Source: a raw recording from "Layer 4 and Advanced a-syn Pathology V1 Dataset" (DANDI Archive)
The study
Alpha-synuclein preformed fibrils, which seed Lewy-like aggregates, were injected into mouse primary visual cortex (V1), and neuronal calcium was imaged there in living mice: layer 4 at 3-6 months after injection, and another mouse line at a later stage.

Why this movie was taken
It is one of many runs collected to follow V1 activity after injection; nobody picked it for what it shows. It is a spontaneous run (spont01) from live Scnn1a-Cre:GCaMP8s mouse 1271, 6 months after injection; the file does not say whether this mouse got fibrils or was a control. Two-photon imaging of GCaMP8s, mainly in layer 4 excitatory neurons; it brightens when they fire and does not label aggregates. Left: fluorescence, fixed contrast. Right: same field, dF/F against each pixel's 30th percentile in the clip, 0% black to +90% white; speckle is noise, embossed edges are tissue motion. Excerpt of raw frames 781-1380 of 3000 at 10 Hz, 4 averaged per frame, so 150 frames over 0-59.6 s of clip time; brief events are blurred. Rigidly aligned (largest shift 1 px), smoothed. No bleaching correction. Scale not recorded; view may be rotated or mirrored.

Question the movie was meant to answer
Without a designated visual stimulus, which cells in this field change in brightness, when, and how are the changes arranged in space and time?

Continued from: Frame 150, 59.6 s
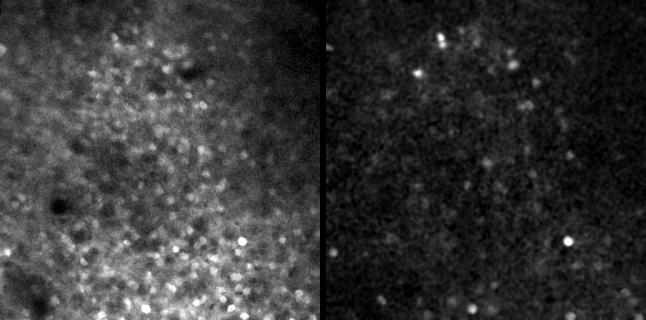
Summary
Excitatory neurons of V1, mainly in layer 4, combine thalamic input with local recurrent excitation; when they fire, calcium brightens GCaMP8s, then clears. At 0.0 s one dense-region neuron and one edge neuron dominated, then dimmed. A brief shared rise crossed the tissue between somata at 2.0 s and was gone by 2.8 s. Small, changing sets followed: a few scattered cells at 10.4 s, mainly one upper neuron at 18.0 s, then upper somata that came up at 28.8–29.2 s, dipped, and returned at 30.4 s, joined by a dense-region soma. At 37.6 s several scattered cells switched on in one 0.4 s bin, and after about 43 s many more were active. A mid-field neuron led for about 10 s, upper and dense-region neurons took over by 48.0 s, and a mid-field pair led from 50.0 s. By 59.6 s the dense-region neuron that dominated at the start was again at the display ceiling. Shared rises recurred throughout as short episodes, probably from common input to axons and dendrites, with motion, focus or brightness change contributing. Many neurons kept their own timing, as expected when cell-specific input and local coupling shape firing.

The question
Partly answered. Scattered somata across the labelled tissue changed brightness, most clearly in the dense and upper regions, and few in the dim flank. On average about 2 somata stood more than 20% above their surroundings from 3 to 28 s, 5 from 28 to 36 s, 9 from 37 to 43 s and 21 after that. Individual rises lasted from about a second to ten or more, with staggered onsets and occasional overlap (28.8, 37.6, 43.6, 57.6 s). Fieldwide fluctuations of roughly 10–20%, as at 2.0, 30.4, 41.6 and 51.2 s, often changed within one 0.4 s step and came and went separately from many somata. Opposite sides of the field rose and fell in the same bin, so no wave was resolved, but 0.4 s bins could hide one. Spike counts, causes and treatment effects stay unknown, and motion, focus or brightness change limits the between-soma result.

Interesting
First, strong somatic activity became more widespread, in steps at about 37.6 and 43 s. This could reflect arousal or a network-state change. Fairly sure of the increase: many compact somata brightened strongly at different moments while few dimmed as much, and the dark landmarks largely kept their pattern. A small focus change is not excluded and the cause is unknown. Recording pupil, running and axial position over the full run would test it.

Second, somata and the tissue between them separated: several neurons stayed bright as shared signal collapsed at 42.0 and 48.0 s. Cell-specific bursts may ride on weaker common input; in other V1 recordings, neuropil signal is highly coherent over at least 200 µm and correlates far better than cell pairs do (PMC5519560). Fairly sure of the separation, less of its source, because the shared signal scaled almost evenly with brightness, dim flank included, as a change in excitation or gain also would. Comparable fluctuations occur in other runs of this study, so they are not special to this mouse. Sparse soma-targeted GCaMP, separate imaging of thalamic axons and an inert reference dye would help.

Third, neighbours coupled only briefly: the adjacent pair rose together at 41.6 s and rebounded by 43.2 s, whereas two upper somata jumped together at 57.6 s, then diverged. Coupling may depend on state, but with so few events chance or overlapping light remains possible. Faster imaging with neuropil correction, shuffled-time correlations over the full run and single-cell photostimulation would test this.

